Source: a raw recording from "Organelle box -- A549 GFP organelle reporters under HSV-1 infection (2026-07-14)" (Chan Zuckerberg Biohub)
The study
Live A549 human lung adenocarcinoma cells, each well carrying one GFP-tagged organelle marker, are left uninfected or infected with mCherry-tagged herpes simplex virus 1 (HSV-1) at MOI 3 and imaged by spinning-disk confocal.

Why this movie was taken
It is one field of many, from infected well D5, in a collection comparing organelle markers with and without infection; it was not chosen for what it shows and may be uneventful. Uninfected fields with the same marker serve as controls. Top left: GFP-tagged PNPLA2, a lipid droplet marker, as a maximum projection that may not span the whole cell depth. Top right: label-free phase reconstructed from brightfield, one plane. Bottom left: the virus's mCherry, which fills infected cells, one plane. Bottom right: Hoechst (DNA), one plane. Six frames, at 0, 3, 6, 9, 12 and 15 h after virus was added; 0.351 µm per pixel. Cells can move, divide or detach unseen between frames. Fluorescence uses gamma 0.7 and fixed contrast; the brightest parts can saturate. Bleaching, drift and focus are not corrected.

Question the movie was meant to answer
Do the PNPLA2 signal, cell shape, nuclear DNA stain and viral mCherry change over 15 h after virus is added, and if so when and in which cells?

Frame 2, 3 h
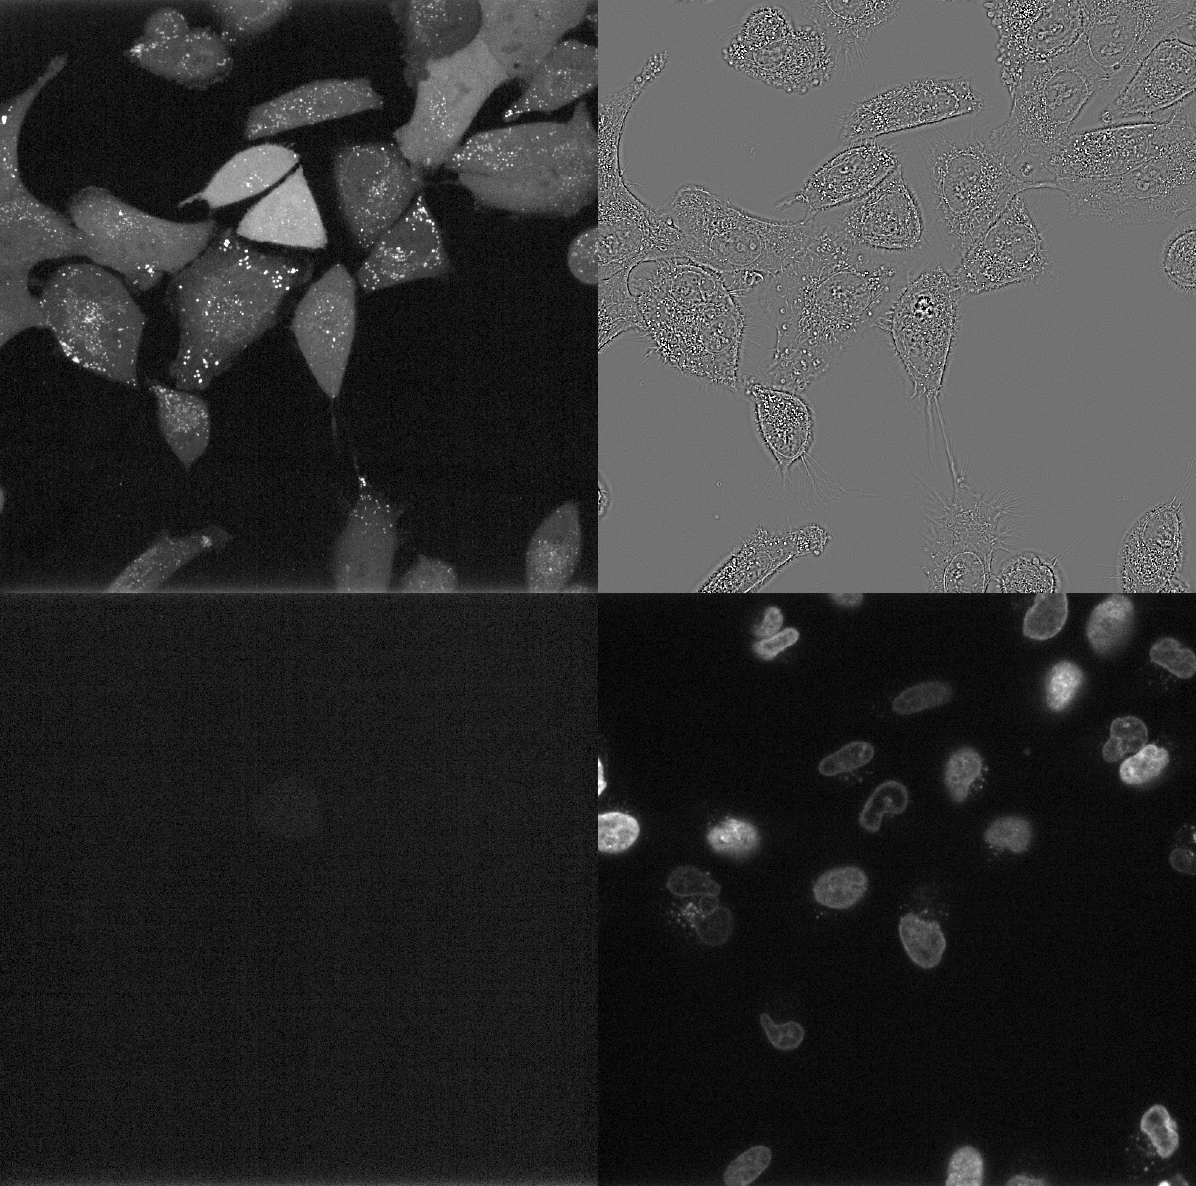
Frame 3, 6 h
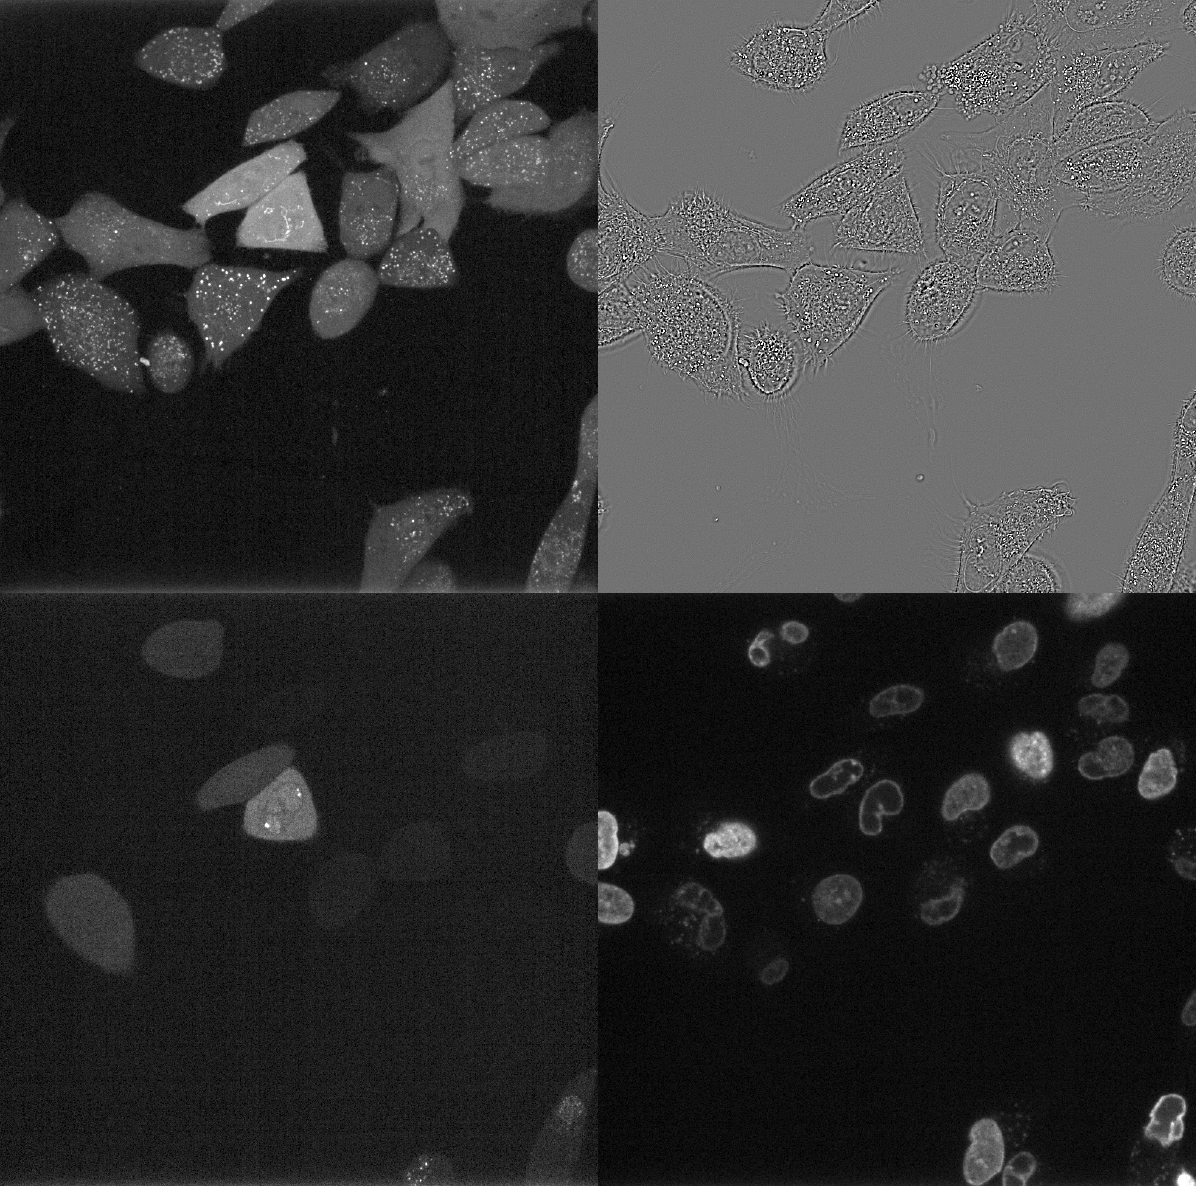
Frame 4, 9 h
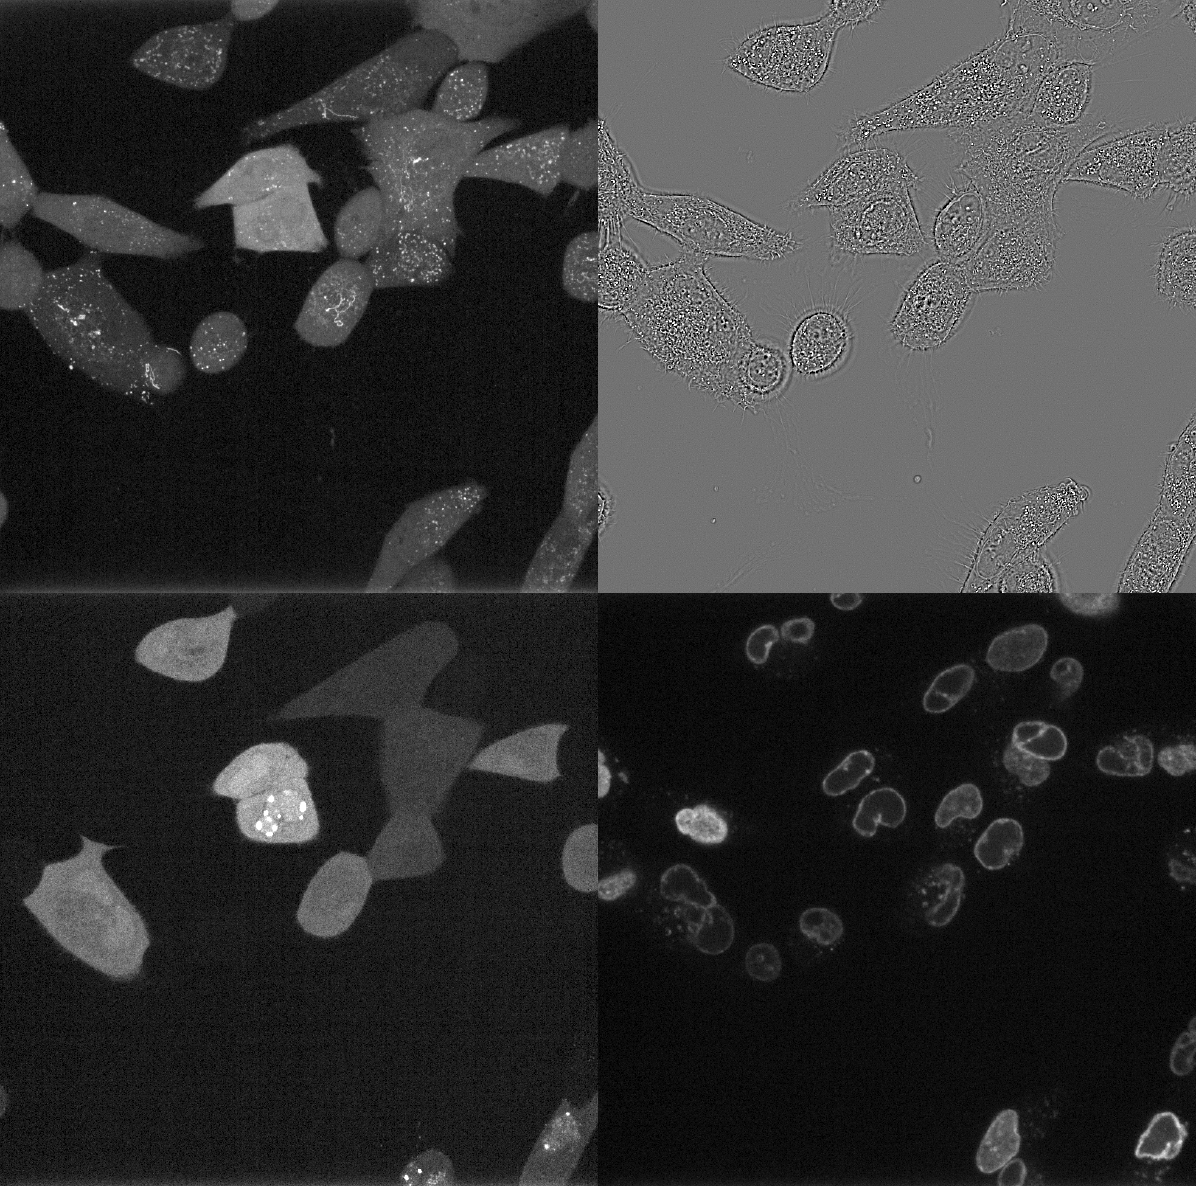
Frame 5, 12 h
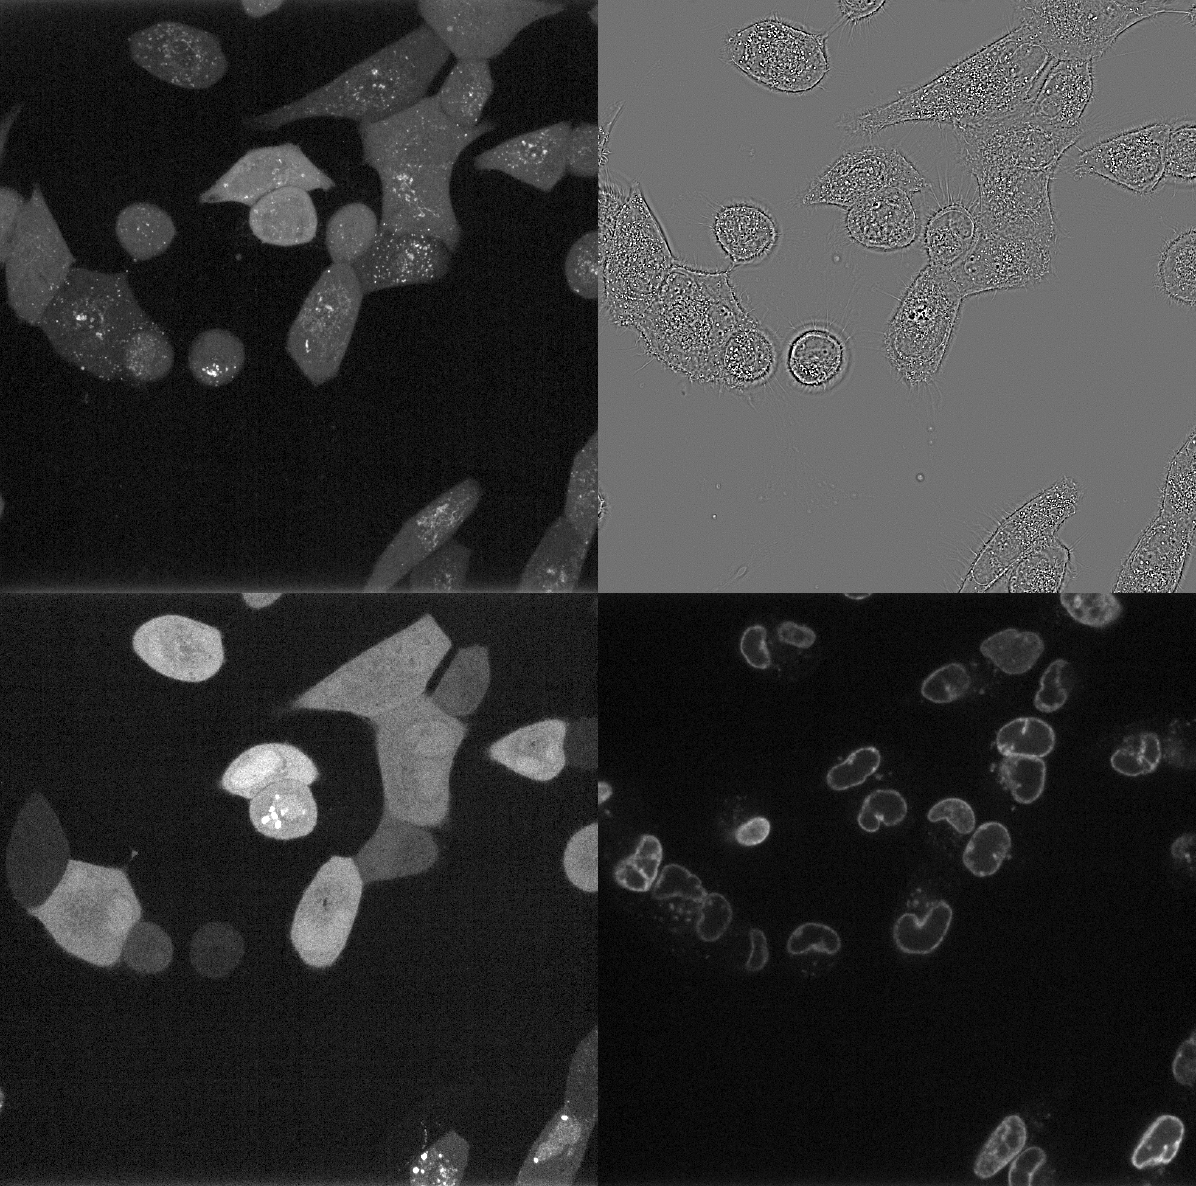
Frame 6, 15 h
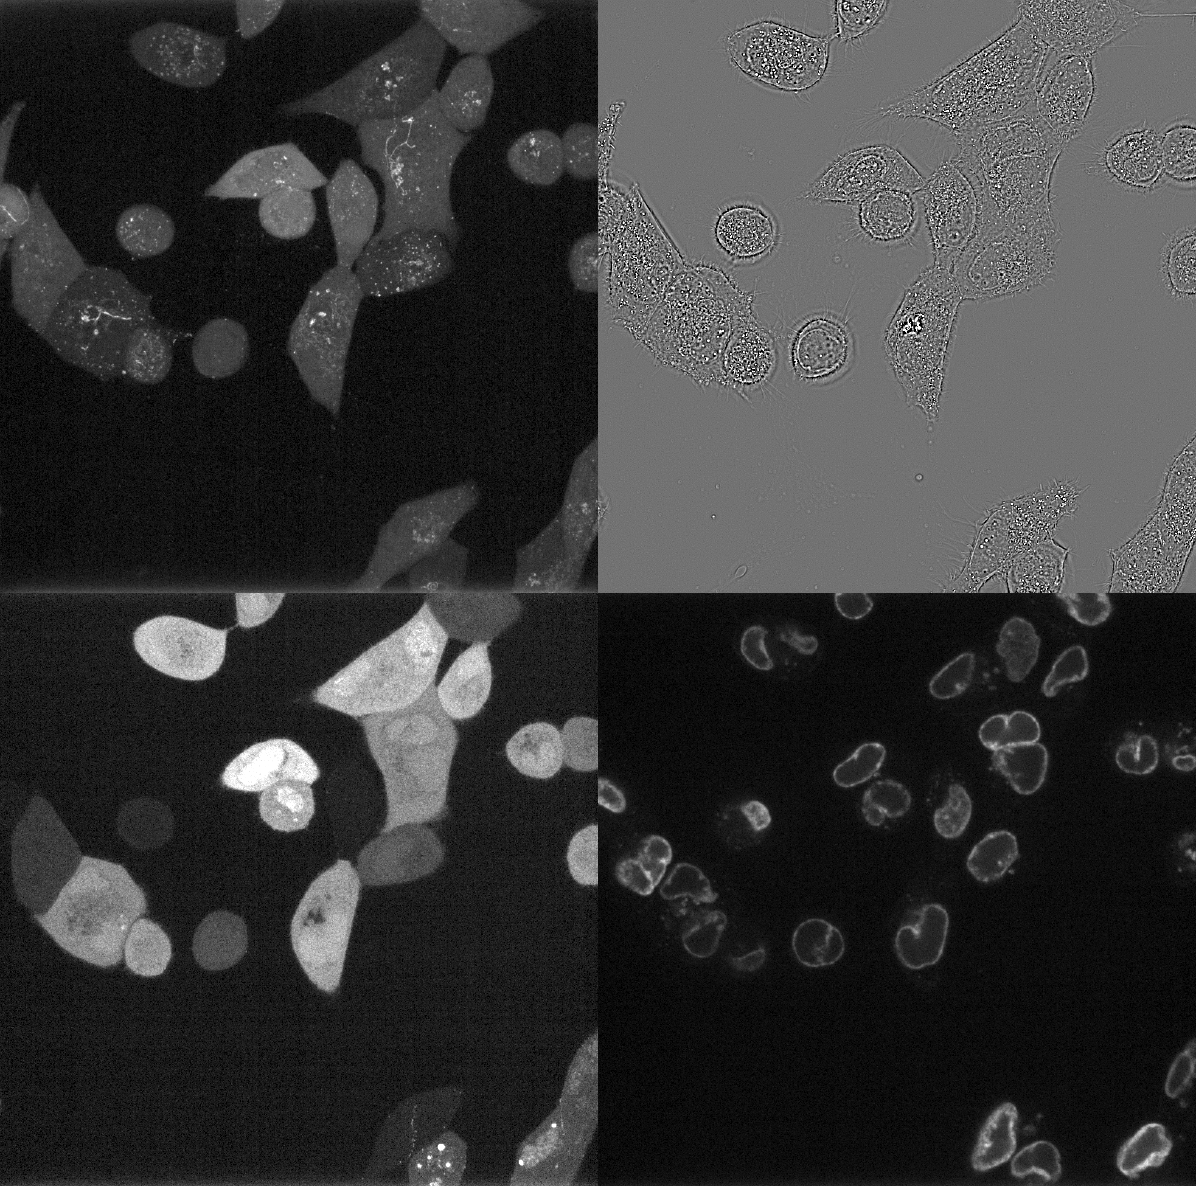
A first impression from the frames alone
Nuclear DNA is hollowed or rimmed hours before viral mCherry can be detected. Frames: several nuclei have rimmed or thinned DNA at 3 h, when mCherry is barely detectable in one cell. The compact small cell is rimmed at 3 h and turns mCherry-positive only at 12 h. The central cell is partly cleared at 9 h and positive at 12 h. Known: HSV-1 replication compartments displace chromatin. Inference: DNA layout may report infection earlier than the reporter, or the reporter depends on a late or weak promoter. One-plane Hoechst and focus could contribute.

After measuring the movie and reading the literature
Nuclear hollowing does not clearly outrun virus reporter
In herpes-infected lung cells, full emptying of DNA from the nuclear centre was never seen before the red virus reporter became measurable (0 of 40 tracked nuclei), so the claimed hours-long early warning is not supported, although partial clearing less than one 3-hour interval earlier cannot be ruled out.

Tests first. The decisive ones (stain for ICP4 or ICP8, blocked viral DNA synthesis, z-stacks, sampling finer than 3 h) cannot be run on these files. Cause, and order within one interval, stay untested.

HSV-1 replicates in nuclear compartments that push host chromatin to the nuclear envelope. The first reader saw rimmed nuclei before mCherry and proposed that DNA layout reports infection hours earlier. Rimmed outlines are there; a lead of hours is not.

I measured four infected fields (two wells) and two uninfected fields (two wells). Full hollowing (rim/centre above 1.6) occurs in 137 of 185 mCherry-positive nuclei, 1 of 287 mCherry-negative nuclei and 1 of 344 uninfected nuclei. In 40 tracks with both onsets inside the movie, hollowing came first in 0, in the same frame in 28 and later in 12. Inspection shows the 12 are overstated: several are already partly cleared at mCherry onset, one link is wrong and one frame is defocused. The safe reading is 'same interval', not 'reporter first'.

The named cells agree. The compact cell is within or at the edge of the uninfected range until 12 h, when it hollows as mCherry appears. The central cell is partly cleared at 9 h with mCherry at 7.8 against a noise SD of 1.1. The triangular cell changes in both channels at 3 h.

Against my reading: a patch measure finds 3 of 37 one-frame leads, all in field C5_1, and a loose rim cut-off finds 6 of 42. Two of the three patch leads have sub-cut-off mCherry and the third an uncertain link. The lower-right edge cell is 1.64 at 3 h with mCherry 2-3. Raising the mCherry cut-off to 20 makes 9 of 40 tracks hollow first, and to 100, 16 of 34: order depends on detection, and rawer data could move either onset.

mCherry-negative nuclei in infected wells also score higher than uninfected ones when unmatched. They are sharper-edged, already at 0 h; among sharp nuclei the difference is small (1.26 vs 1.22, p=0.19), but only 31 uninfected nuclei qualify and matching may remove some real signal. Rounding or focal plane is my inference. Both channels are single slices, so projection is not involved; focus can mimic weak rims, not full hollowing.

One bright tracked cell of 28 stays unhollowed to 15 h, resembling reporter-positive cells published as halting before replication compartments; untested here.

Nearest opened paper, PMC6832731, already shows Hoechst-stained chromatin displaced as ICP4 compartments expand. What remains new is only timing against this unnamed mCherry construct, unresolved at 3 h.

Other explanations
1. True lead within one 3 h interval in a minority of cells (about 20%). For: 3/37 patch leads, all in C5_1; lower-right cell. Weakness, from the montage: two of the three have sub-cut-off mCherry of 2.7 and 3.7 that becomes 239 and 148 next frame; the third looks mottled rather than emptied and its area falls from 1499 to 826 px, so its link is uncertain. Matched patch excess 7/132 vs 1/79, p=0.26.
2. Hours-long general lead: against, 0/40 at the sensitive cut-off.
3. Pure focus or projection artefact with no hollowing: rejected; 137/185 mCherry-positive vs 1/344 uninfected nuclei. Focus can still explain weak rims in mCherry-negative nuclei.
4. Hoechst bleaching or dilution: uninfected nuclei dim without hollowing.
5. mCherry leads: up to 12/40, overstated as above. A real example (D5_12, 336,364) has mCherry 82 at 12 h with rim 1.43. One of 28 bright tracks (main, top) is unhollowed to 15 h with mCherry 632; its montage from 6 h looks consistent. Cause untested.

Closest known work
Nearest, PMC6832731 (opened): live Hoechst with EYFP-ICP4 HSV-1, MOI 5, Vero; ICP4 foci at 2 h, larger compartment about 4 h, chromatin relocated as it expands. Same hollowing; differs in cell type, immediate-early nuclear reporter and 10 min sampling. Caption of Figure 1 and Movie S1 suggest they show it. Left as new: only the timing relative to this uncharacterised mCherry in A549, unresolved within 3 h.
PMC8673650 (opened): Hoechst with VP26-mCherry, Vero, 4/8/12 h; chromatin-empty regions grow; different cells at each time.
PMC5671993 (opened): CMV-mCherry HSV-1 with Hoechst, MOI 5; onset mostly 100-300 min, spread over 3 h; chromatin layout not scored in passages read.
PMC6570482 (opened): ICP4-positive cells that stop before replication compartments; resembles the bright unhollowed cell.
PMC10901367 (opened): early YFP/late mCherry-VP26 timing, no chromatin layout in passages read.
PMC7948757 (opened): ICP0/gC timestamp reporter; cites chromatin displacement.
PMC5378911, PMC5473834, PMC13757682 (abstracts only): chromatin marginalisation.

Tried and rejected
Uncorrected mCherry (SD 2.8 at 0 h) replaced by fixed-pattern correction (SD 1.1). Rim cut-off 1.42: 6/42 leads, not specific, since sharp uninfected nuclei cross it too (3/31). Patch score added because nucleoli and lobes confuse the rim score. mCherry cut-offs 4.6-100 tested. Tracks are nearest-neighbour within 45 px at 3 h gaps; I inspected all 3 lead, all 12 later and half (14) of the same-frame tracks, finding at least one merged-nuclei link and uncertain ones. The other 14 were not inspected. Crowded or strongly lobed nuclei were excluded.
Artefact check: Hoechst and mCherry are single slices, so GFP projection cannot produce this, and no averaging over time was used. Single-plane focus can mimic weak rims. The 8-bit gamma display limits faint mCherry, so detection limits here may be worse than in raw data. Fields of one well may overlap, so 40 tracks may not all be independent.

